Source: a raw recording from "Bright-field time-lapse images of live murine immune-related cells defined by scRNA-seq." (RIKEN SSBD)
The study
The depositors filmed single live mouse cells, then isolated them with an automated cell picker and profiled them by single-cell RNA sequencing, which gave each cell its type. One set covers three cell lines (T cell, leukemia, hematopoietic progenitor); the other covers primary blood CD4+ T, CD8+ T and B cells.

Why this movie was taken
It is one of many recordings pairing a cell's appearance over time with its sequencing-defined type, and was not chosen for a particular event. This cell was assigned to the hematopoietic progenitor line; the three lines were apparently imaged as a mixture (inferred from the file name). Greyscale bright field, Nikon Ti2-E inverted microscope, 20x objective, one focal plane, no fluorescent marker; brightness is optical contrast and depends on focus. 30 frames, 1 min apart, 0 to 29 min. The field is 32 x 32 µm, enlarged 4x (0.08 µm per pixel as shown; original sampling 0.32 µm), with fixed contrast and no averaging. The crop appears re-centred on the cell in each frame (inferred), so travel cannot be measured. No treatment or stimulus is recorded; medium, temperature and substrate are unknown.

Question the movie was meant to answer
What do the outline, size and internal texture of a live cell of this type look like in bright field, and do they change over 29 min?

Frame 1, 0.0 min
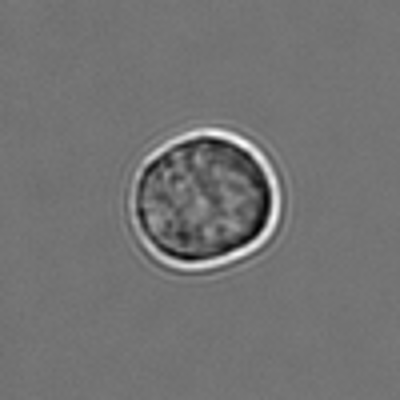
This is a single live mouse hematopoietic progenitor, a cell line that in culture typically grows in suspension, held round by a contractile actomyosin cortex under the plasma membrane, balanced against osmotic pressure. In such progenitors a large nucleus usually fills most of the cell, leaving a thin shell of cytoplasm packed with mitochondria, vesicles and ribosomes that support growth and division. With no stimulus recorded, the movie samples baseline behaviour: whether the cortex holds the shape, and whether organelles rearrange, over 29 min in a cell whose identity was later assigned from its transcriptome.

At the start the cell is intact and compact, about 10–11 µm across, with a continuous, sharply refracting edge and no blebs, uropod or lamellipodium. Its outline is not a perfect circle: flatter stretches meet at soft corners, so cortical tension is probably slightly uneven, or the cell touches the substrate lightly. The interior is mottled, with small dark granules more distinct toward one side and smoother, broader patches opposite. The granules could be mitochondria or vesicles and the smoother area part of the nucleus, but without a label, and with contrast set by focus, I can't draw the nuclear boundary. Nothing here indicates a cleavage furrow or apoptotic fragmentation.

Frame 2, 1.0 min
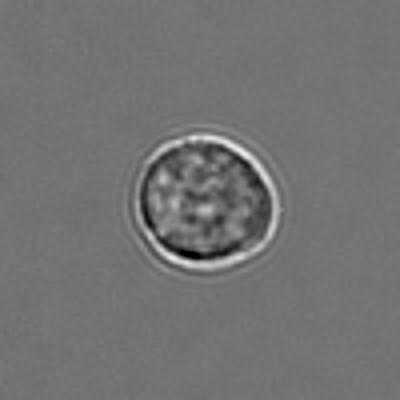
The progenitor remodels its surface within a minute while keeping roughly its size, as expected if cortical tension varies locally around an otherwise intact actomyosin shell. One of its flattened sides has rounded out, but another persists, and a new straight stretch runs down the neighbouring shoulder to meet it at a sharper, blunt corner. At that corner the dark inner margin has faded and the cytoplasm next to the membrane looks smoother, so the cortex may be yielding slightly there. It is too shallow to call a bleb or a leading edge.

The internal pattern has changed almost completely: dark granules now cluster around a small bright spot near the centre, and the earlier granular and smoother sides can no longer be matched. No simple turn in the image plane brings the two patterns into register, so rotation alone doesn't explain it. The loosely held cell may have rolled out of plane, organelles may have moved by motor transport and cytoplasmic agitation, or the focal plane may have shifted, as the thinner edge halo suggests.

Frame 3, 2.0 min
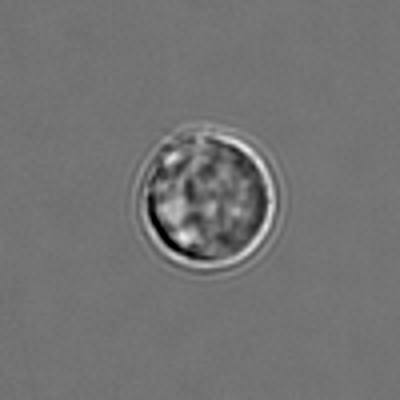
The progenitor has pulled most of its surface into a smooth arc, while a cap covering roughly a quarter of its perimeter now behaves differently. The straight shoulder and blunt corner are gone, so any yielding there lasted no more than a minute or two and led to neither a bleb nor a leading edge. That fits a cortex that evens out its tension quickly.

Along the cap the sharp refracting rim breaks up, ending at a small notch, and dark granules and a bright spot lie right against a faint margin less than 1 µm beyond them. The membrane there is probably lifting into a low bleb or ruffle where the cortex is weaker; a surface tilted out of the focal plane could look similar. Bulging that persists or retracts would favour a bleb.

Inside, contrast is stronger and coarser, with broad bright patches beside the opposite margin, but the pattern is not wholly new: the bright spot near the centre and part of the surrounding mottling keep their orientation. The cell therefore probably turned little this minute, and local reshaping explains the lost corner better than a roll.

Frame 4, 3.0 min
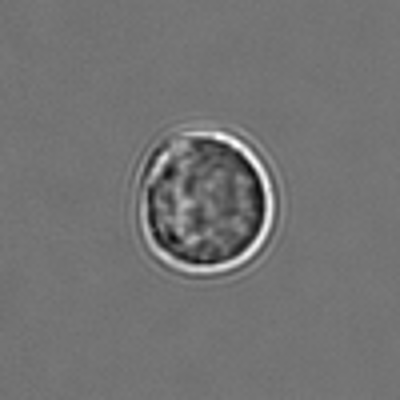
The progenitor appears to be drawing its raised cap back in, the behaviour that favours a low bleb over a surface merely tilted out of focus. The sharp rim has re-formed over part of the cap, leaving a smaller stretch where a thin, dark crescent lies outside a short, bright, nearly straight line. That line may mark the cell body's old boundary, with membrane still lifted beyond it. In blebbing cells generally, actin and myosin reassemble beneath detached membrane and pull it back within a minute or two; that is probably happening here, though a membrane fold could look the same.

The cap stays in about the same place, and an elongated dark granule beside the centre seems to persist, so the cell probably rolled little this minute. Elsewhere the broad bright patches have faded into finer, more even mottling and the thick, dark margin beside them has thinned; organelle movement or a small focus shift could explain this. The cell's size holds, with no sign of division or fragmentation.

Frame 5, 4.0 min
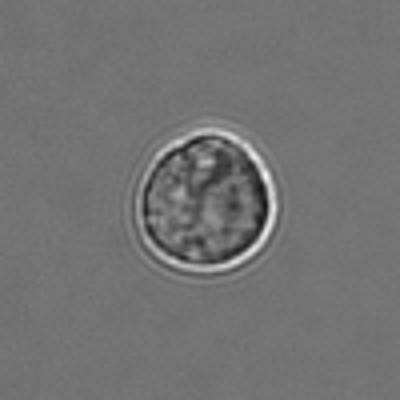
The progenitor has restored a single, continuous surface where the cap had lifted, so the cap lasted only about two minutes. The double boundary of dark crescent and inner bright line is gone, replaced by one refracting rim. That supports a low bleb re-covered by actomyosin cortex, but recentring hides whether the membrane was pulled in or the cortex rebuilt beneath it. A refolded membrane or a surface tipping back into focus remains possible.

A shallow dent remains near the cap's edge, with the neighbouring stretch gently bowed outward. Cortical tension is probably still uneven there; the dent is too shallow and one-sided for a cleavage furrow.

Inside, a curved dark band now runs from beneath the bowed stretch toward the centre, beside a bright spot. It partly borders a smoother area with small dark spots, possibly nucleus and nucleoli. The earlier granules cannot be matched, so rolling, organelle movement or a focus shift could have exposed this view.

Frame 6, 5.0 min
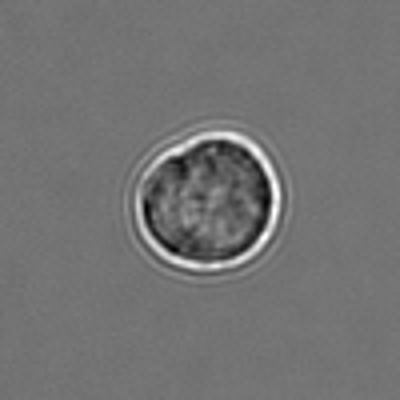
The progenitor keeps and deepens its dent instead of smoothing it within a minute, as it did the earlier blunt corner. The notch lies in about the same place, between a broad, rounded shoulder where the cap was and a flatter stretch ending in a soft corner, though it is still only about 0.1–0.2 µm deep. Cortical actomyosin is probably pulling harder at the dent than in its neighbours, or membrane left from the cap is still folded there. The opposite margin stays smoothly convex, so there is still no sign of a cleavage furrow.

Along the flatter stretch the dark inner margin has largely faded and the rim thins toward the corner. The cortex may be yielding there or that surface may be tilted, but this side of the rim has been the paler one since the start, so uneven illumination may explain part of it. A dark patch now sits just beneath the dent, either crowded organelles or the fold's own shadow.

The curved band and smooth area have given way to finer mottling, leaving the nuclear reading unconfirmed. The thicker, brighter rim suggests a focus change contributed, so I can't infer organelle movement.

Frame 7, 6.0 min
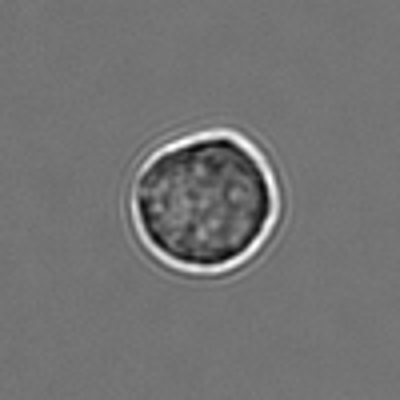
The progenitor has largely released its dent, after about two minutes, and redistributed the unevenness along its surface. The notch has opened into a nearly straight stretch, and the broad shoulder beside it has sharpened into a blunt corner, with a second, weaker corner on the neighbouring flank. The dark patch under the dent went with it, which favours the fold's own shadow over crowded organelles. Actomyosin tension has probably evened out across the notch while the surface on both sides of the shoulder flattened. The coarse internal mottling keeps much of its arrangement and orientation, so a roll is the less likely explanation.

Unlike the corner at 1 min, this one keeps a thick, dark inner margin, so it shows no sign of cortical yielding. The margin has partly returned along the formerly faded flatter stretch, leaving a gap only at its far soft corner, where weak cortex or a tilted surface remains possible.

Small bright spots, one partly ringed by a dark arc, may be vesicles, but individual spots cannot be traced back. Overall size holds.

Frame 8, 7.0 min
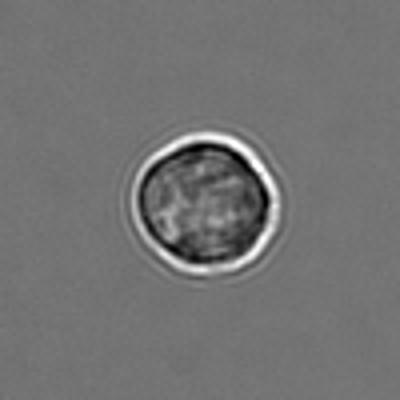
The progenitor rounds off its blunt corner within a minute, so the peak beside the old dent was as short-lived as the corner at 1 min. The neighbouring flank now runs straighter, even slightly hollow, down to the formerly weaker corner, which has become the more prominent one. Local actomyosin tension is probably still shifting around the cortex, though a slight roll could exchange one ridge for another.

The gap in the dark margin at the far soft corner has closed. If the cortex was weak there, it produced no bleb; a surface tilting back into profile explains the recovery equally well. Beside the prominent corner the rim dims and the margin below it spreads inward, so that stretch may now be tilted or gently folded.

Inside, the spots give way to streaks and a bright, branching patch near one margin, perhaps organelles bordering the nucleus. One bright spot beneath the rounded corner seems to hold its place, but the rest of the pattern no longer matches, so a roll out of plane or a focus shift stays open. Size is essentially unchanged.

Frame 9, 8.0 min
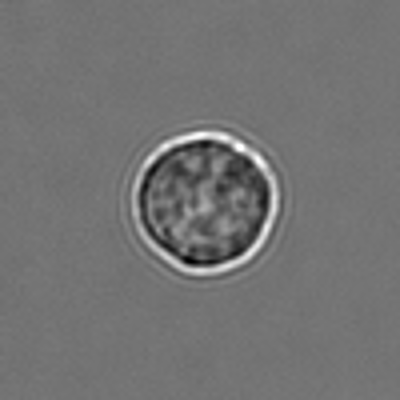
The progenitor rounds up further, and the unevenness of its surface narrows to a small fold. The prominent corner has softened to a gentle bend in about the same place, and the lower part of the slightly hollow flank above it now bows outward. A tiny kink remains at that flank's upper end, where a bright bead sits on the rim and the dark inner margin breaks. Cortical actomyosin has probably evened out its tension along the flank, leaving a little slack membrane pinched there. A vesicle against the membrane could give the same bead, and a slight roll could have carried part of the corner out of profile.

On the opposite side, a stretch that was already fairly flat straightens further toward a soft corner that keeps a thick dark margin, so it shows no sign of yielding or blebbing.

The streaks and branching bright patch have given way to coarse mottling spread through the cell, and no granule can be traced. Organelle movement, rolling or the focus change suggested by the thinner rim could each explain this. Size holds.

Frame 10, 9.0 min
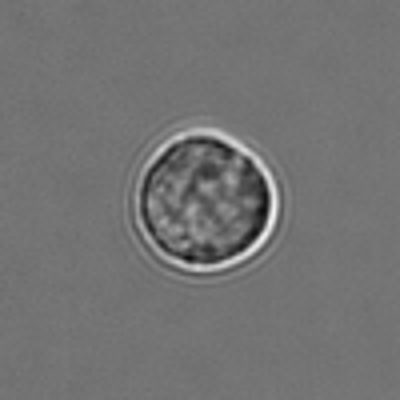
The progenitor smooths out its small fold but leaves a flattened stretch of surface in its place. The bright bead has gone and the rim runs almost straight across the spot, while the dark inner margin is still broken there, with a paler patch just beneath. Cortical tension has probably taken up the pinched membrane without restoring the full curve. A vesicle that moved inward from the rim could also account for the patch.

On the opposite side, the straight stretch bows outward and its soft corner rounds off, so that corner too was brief. A dark spot on the margin there stays put, leaving only a slight kink in the rim. With the margin gap also holding its place, the cell probably turned little in the image plane, so local reshaping explains the outline better than rotation.

Inside, the mottling is finer, with a dark patch and trailing band off-centre. None of it matches the previous pattern, so organelle movement, a small focus shift or an out-of-plane roll could each have produced it, and the nucleus remains undefined. Size is essentially unchanged.

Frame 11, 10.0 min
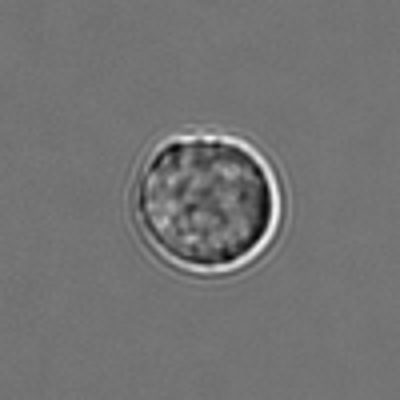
The progenitor loosens part of its surface and may also have turned in the image plane, though the evidence for a turn is mixed. The flattened stretch and the dark spot on the opposite margin both appear about 35–40° further round in the same direction, as a turn would carry them. But the internal pattern does not follow that turn, so one flat stretch may equally have relaxed as another formed. The flattened stretch is now straighter and its rim is broken into bright beads, perhaps slack membrane puckering where cortical tension is uneven.

On the neighbouring flank, the bright rim fades over a short arc, leaving a thin dark crescent just outside pale, granular cytoplasm. This resembles the cap at 2–3 min, so the membrane may be lifting into another low bleb. A surface tilted out of profile remains plausible, and this is the side where the rim has been palest throughout, which exaggerates the fading. The far side stays smoothly convex, with a thick dark margin.

The interior is more finely speckled, and no granule can be confidently carried over from the minute before. Overall size holds, with no cleavage furrow.

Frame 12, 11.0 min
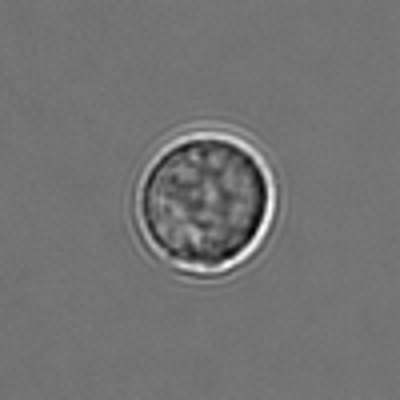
The progenitor restores an almost circular outline, with its cortex re-tensioned over both places that had loosened. The flattened, beaded stretch now curves smoothly. The neighbouring flank has regained a continuous rim and dark inner margin, so if a bleb was starting there it was shallow and gone within a minute or so. A surface tilting back into profile remains just as plausible.

The unevenness now sits on the side roughly opposite the old flat stretch, where the rim thins, then breaks into bright beads over a low bulge ending at a slight dent. Membrane is probably slack or puckered there. A turn within the image plane is a poor explanation, because the faded flank does not reappear beside it in the matching position; new local slackening or an out-of-plane roll fits better.

Inside, the granules have softened into broader, lower-contrast mottling that cannot be matched to the earlier pattern, so rolling, organelle movement and a focus shift remain unresolved. Overall size holds.

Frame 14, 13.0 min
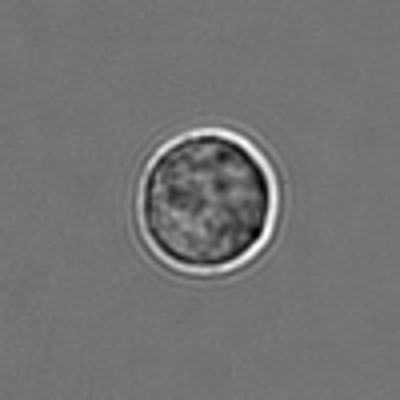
The progenitor first clears the unevenness left at 11 min, then develops a new angle elsewhere. By 12 min a continuous rim and thick dark margin replace the beaded bulge and dent, so that slackness lasted no more than about a minute. Cortical tension probably took up the loose membrane, although an out-of-plane roll could have hidden it.

By 13 min, one flank is flatter and a blunt corner has formed farther along it. A diffuse dark patch already lay beneath that site at 12 min, and a compact, very dark spot now sits there against the margin. Granules or a vesicle may have been pressed against the cortex, or the membrane may have folded there, casting its own shadow as at the 5 min dent. The rim stays unbroken, so nothing suggests a bleb.

A curved dark band at 12 min roughly matches a broader patch at 13 min. With the marginal spot also holding position, this weakly argues against a large roll in that last minute. Size is essentially unchanged.

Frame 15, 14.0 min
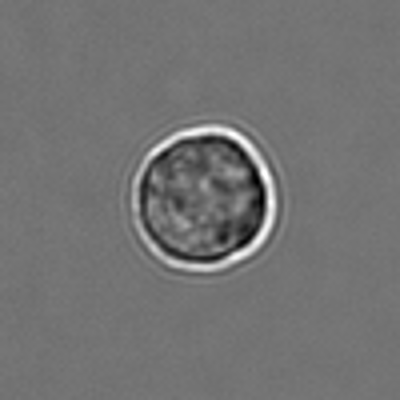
The progenitor reshapes its cortex on several sides at once, turning a nearly round outline into a softly polygonal one. The blunt corner broadens into a rounded shoulder, and the surface beside it goes flat, at most barely hollow. Two flanks on the far side flatten and meet at a rounded corner. Actomyosin tension is probably uneven around the shell. The rim and dark margin remain continuous, so nothing suggests a bleb, and the flattened flank is too shallow and one-sided for a furrow.

Several internal landmarks persist in place: a dark patch off-centre, a dark spot nearer the middle that is now elongated, and a bright patch beside the flattened flank. The interior keeps its orientation clearly this minute, which favours local cortical reshaping over a roll. The very dark marginal spot gives way to a more diffuse patch, with a separate dark spot about 2 µm away and 1 µm deeper inside. Granules may have moved inward, but a fold's shadow fading while another granule entered focus is equally possible. Size holds.

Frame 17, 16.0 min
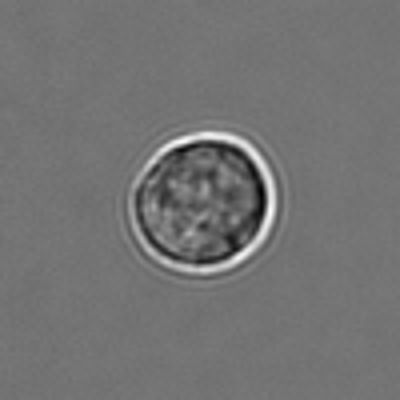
The progenitor first evens out its cortex, then loosens one flank. By 15 min the shoulder and flattened flanks of the polygonal outline have relaxed into a near-circle with a continuous dark margin, so that unevenness lasted about a minute. By 16 min one flank has straightened down to a new blunt corner. Just inside the straight stretch the dark margin is interrupted by thin bright and dark streaks running along the surface. Membrane is probably folded or slightly detached from the actomyosin cortex there; a tilted surface could look similar, and with no outward bulge I wouldn't call it a bleb. The dimmer rim at the corner says little, because that side has been paler throughout.

Dark patches on either side of the centre, and a dark area near the flank flattened at 14 min, stay roughly in place throughout. That favours local cortical reshaping over a large roll. The dark area now narrows to a compact spot touching the margin although that flank has rounded, so granules seem likelier than a fold's shadow. Size changes little.

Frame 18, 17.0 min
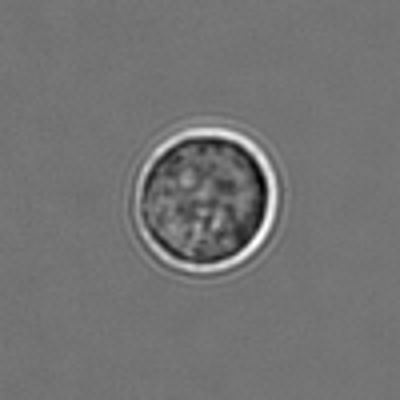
The progenitor evens out its cortex again, drawing the loosened flank back into a smooth curve within a minute. The blunt corner has gone, and a single dark margin replaces the streaks beneath the straight stretch, so any folded or lifted membrane there has probably been taken up by actomyosin tension. A tilted surface returning to profile would look similar. Only near the former corner does the margin stay thin and broken. That could be a remaining weak spot, but there is no bulge, and contrast on this side has been low throughout.

The dark patch beyond the centre and the elongated spot nearer the middle roughly keep their places, again favouring local reshaping over a large roll. The compact spot touching the margin spreads into a diffuse patch, as at 14 min; this may be granules dispersing or leaving focus. On the side that loosened, the other dark patch breaks into finer speckles beside a rounded bright body about 1 µm across, possibly a vesicle. Size holds.

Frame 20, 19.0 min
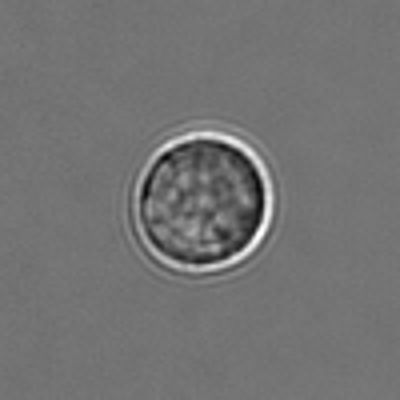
The progenitor flattens its cortex again and recovers within about a minute, apparently at two sites that had already yielded. By 18 min the flank that loosened at 16 min straightens once more to a corner, close to the margin left thin at 17 min. The opposite flank, near the one that flattened at 14 min, is also flatter. By 19 min both have largely rounded out. If the cell has rolled little, this recurrence suggests lasting local differences in actomyosin tension or membrane attachment. The rim never breaks into a bulge, so nothing suggests a bleb.

The dark patch beyond the centre fades but keeps its place, weakly supporting limited rolling. Near the flattened opposite flank, the diffuse dark patch becomes streaked, then a compact spot lies about 1.5 µm inside the margin, as at 14 min. Granules may have moved inward, but different granules entering focus would look similar. Along the once-straight flank, the margin is now very dark in two stretches, probably residual membrane folds or granules against the cortex. Size holds.

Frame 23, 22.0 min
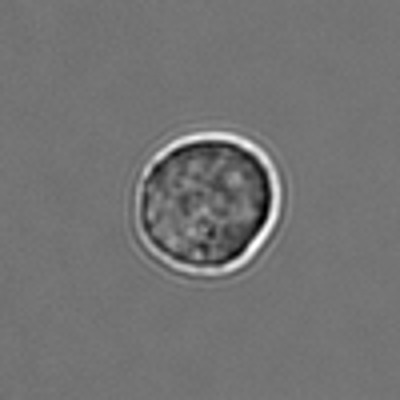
The progenitor again flattens its cortex at the two flanks that yielded before, first one and then the other, but this time it also turns. By 20 min the flank that straightened at 16 and 18 min slopes to a soft corner. By 21 min the internal pattern has rotated by about 20°, and the outline partly follows, so the corner's rounding that minute mixes a turn with any change in cortical tension. By 22 min, with no further turn, the opposite flank is straight, while a small kink with a broken dark margin returns near the first site. The recurrence still suggests lasting local differences in actomyosin tension or membrane attachment, but a cell that can turn could also show the same facets repeatedly. The rim stays continuous, with no bleb, and the flat flank is too one-sided for a furrow.

The compact spot near the flattened flank persists to 20 min. At 21 min a radial dark streak lies about 1 µm away, where the turn would carry that spot, so these are probably the same granules; two separate spots follow. The dark patch beyond the centre moves less and fades at 22 min. Size holds.

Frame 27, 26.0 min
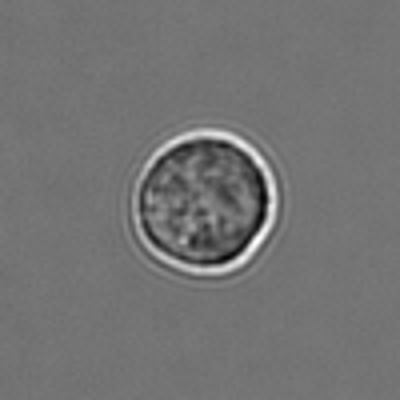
The progenitor lets its flattened flank round out and then flattens it again, while the site opposite settles. The flank relaxes from 22 min to a gentler, straighter stretch by 23–24 min and is nearly circular by 25 min. By 26 min it is flat again in about the same place, so recovery was slower than the usual minute and did not last. It is straight rather than clearly indented. This favours a lasting local difference in actomyosin tension or membrane attachment there, though rocking could bring the same facet back into profile. The opposite kink has smoothed away with a restored dark margin and has not returned by 26 min. The rim forms no bleb.

A compact dark spot about 2.5 µm inside the margin near the flattened flank lies in nearly the same place at 22 and 25 min, then about 1 µm away at 26 min, probably the same granule cluster leaving and re-entering focus. By 26 min granules concentrate on one side, while the other is smoother, possibly nucleus. Size holds.

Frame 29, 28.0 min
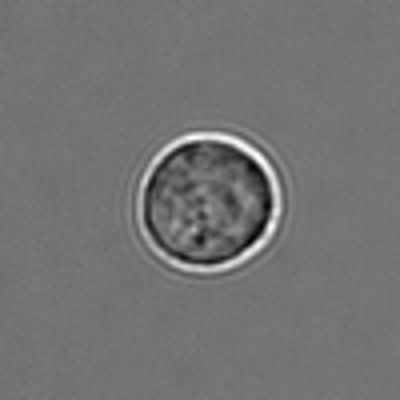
The progenitor rounds its flattened flank within about a minute while the neighbouring flank takes up the flattening, so the cortex is still exchanging local tension. By 27 min the first flank is convex, with small bright breaks in its dark margin that probably mark residual membrane folds. The adjacent flank straightens over a thickened dark margin, with a slight kink at its end. By 28 min the kink has smoothed but the straight stretch persists, and the first flank is somewhat flatter again. The rim stays unbroken, so there is no bleb.

The interior now gives firmer evidence against a large roll: the compact dark spot, its bright neighbour and the elongated dark patch across the centre persist, shifting about 1 µm or less. Local reshaping of the cortex therefore explains the outline best, probably by actomyosin, which nothing here labels. The elongated patch lies in the smoother region and could be a nucleolus, but without a visible nuclear boundary that is a guess. Size holds.

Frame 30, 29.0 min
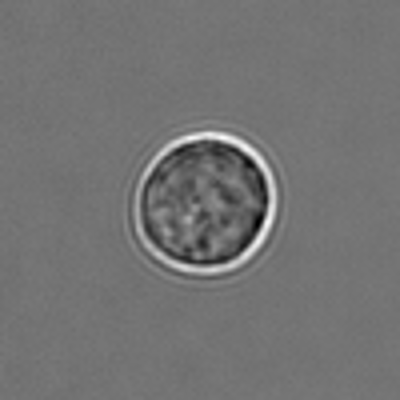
The progenitor ends the recording nearly round, drawing its two flattened flanks and the blunt corner between them into a smoother curve within a minute. Some straightness remains near the flank that flattened at 22 and 26 min, but the rim is continuous. Actomyosin tension has probably evened out again around the cortex. Along a different stretch, thin streaks now run just beneath and parallel to the surface, perhaps shallow membrane folds, as at 16 min; a tilted surface could look similar.

The compact dark spot and the elongated patch across the centre shift by only about half a micrometre, so local reshaping remains likelier than a large roll. A smaller dark spot and a bright one appear between the compact spot and the margin, either granules moving or others entering focus.

Over 29 min this cell stayed about 10–11 µm across and repeatedly flattened, cornered and recovered, mostly within a minute or two, without polarising, dividing or fragmenting. Its nucleus never became clearly outlined.

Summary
A hematopoietic progenitor in suspension is kept round by actomyosin tension in its cortex, balanced against osmotic pressure. Neither is labelled here, so that mechanism comes from other cells: in suspended fibroblasts, cortical myosin II drives irregular shape changes over minutes, and blebbistatin stops them (PMC4275901). The movie shows a live cell about 10–11 µm across whose surface repeatedly flattens or forms corners, then usually recovers within a minute or two. At 2–3 min it lifted a cap that was probably a low bleb, and a single rim had re-formed by 4 min. A dent about 0.1–0.2 µm deep peaked at 5 min and had mostly opened by 6 min. At 10 min one stretch was flat and beaded while a neighbouring flank lost its bright rim; both had recovered by 11 min. From 14 to 28 min the cell mostly flattened and rounded on two roughly opposite flanks, with near-circular moments such as 17 min, and it ended nearly round at 29 min. It did not visibly polarise, divide or fragment.

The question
The movie answers this partly. Outline and size are clear: the cell is compact and near-circular, with a refracting edge, and its diameter stays about 10–11 µm, although halo and focus prevent a volume estimate. The outline does change, as the flat sides at 0 min, dent at 5 min, flat beaded stretch at 10 min and near-circles at 17 and 29 min show. The rim is always paler on the same side, probably from uneven illumination, so local rim brightness is a weak guide to the cortex. The interior is mottled with dark granules and small bright bodies. Its pattern is mostly lost from minute to minute early on, then partly keeps its arrangement from about 13 min; one focal plane cannot fully separate organelle movement from rolling or focus drift. The nucleus is never outlined. One cell cannot show what is typical of its type: two other recordings of this line show conspicuous blebs and protrusions that this cell lacks.

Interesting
1. The cell flattens repeatedly at two roughly opposite flanks (14, 16, 18, 20, 22 and 26 min), and from 11 min its slight oval keeps roughly the same long axis. This could mean lasting differences in cortical tension or membrane attachment. Confidence is moderate: the interior mostly keeps its orientation, but it turned about 20° between 20 and 21 min, so a rocking cell could re-show the same facets. Imaging F-actin, myosin II and ezrin in 3D, with and without blebbistatin, would test it.

2. The cap at 2–4 min had a dark crescent about 0.7 µm outside a straight bright line, consistent with membrane lifting off the cortex and being re-covered. Another cell of this line shows the same line and crescent at unmistakable blebs, and 1–2 min matches known bleb retraction (PMC4632591). Confidence is moderate; a fold or tilted surface could look alike. A membrane dye with an actin reporter, imaged every few seconds, would show whether actin is first absent, then returns.

3. Internal landmarks become more traceable later. Apart from brief matches at 1–3 and 5–6 min, early patterns are lost within a minute, whereas one arrangement partly persists from about 13 to 22 min and another from 25 to 29 min; the two do not match each other. The cell may have settled or attached, and the late elongated dark patch could be a nucleolus. Confidence is low. DNA and nucleolar dyes in z-stacks, plus substrate-contact imaging, would test both.

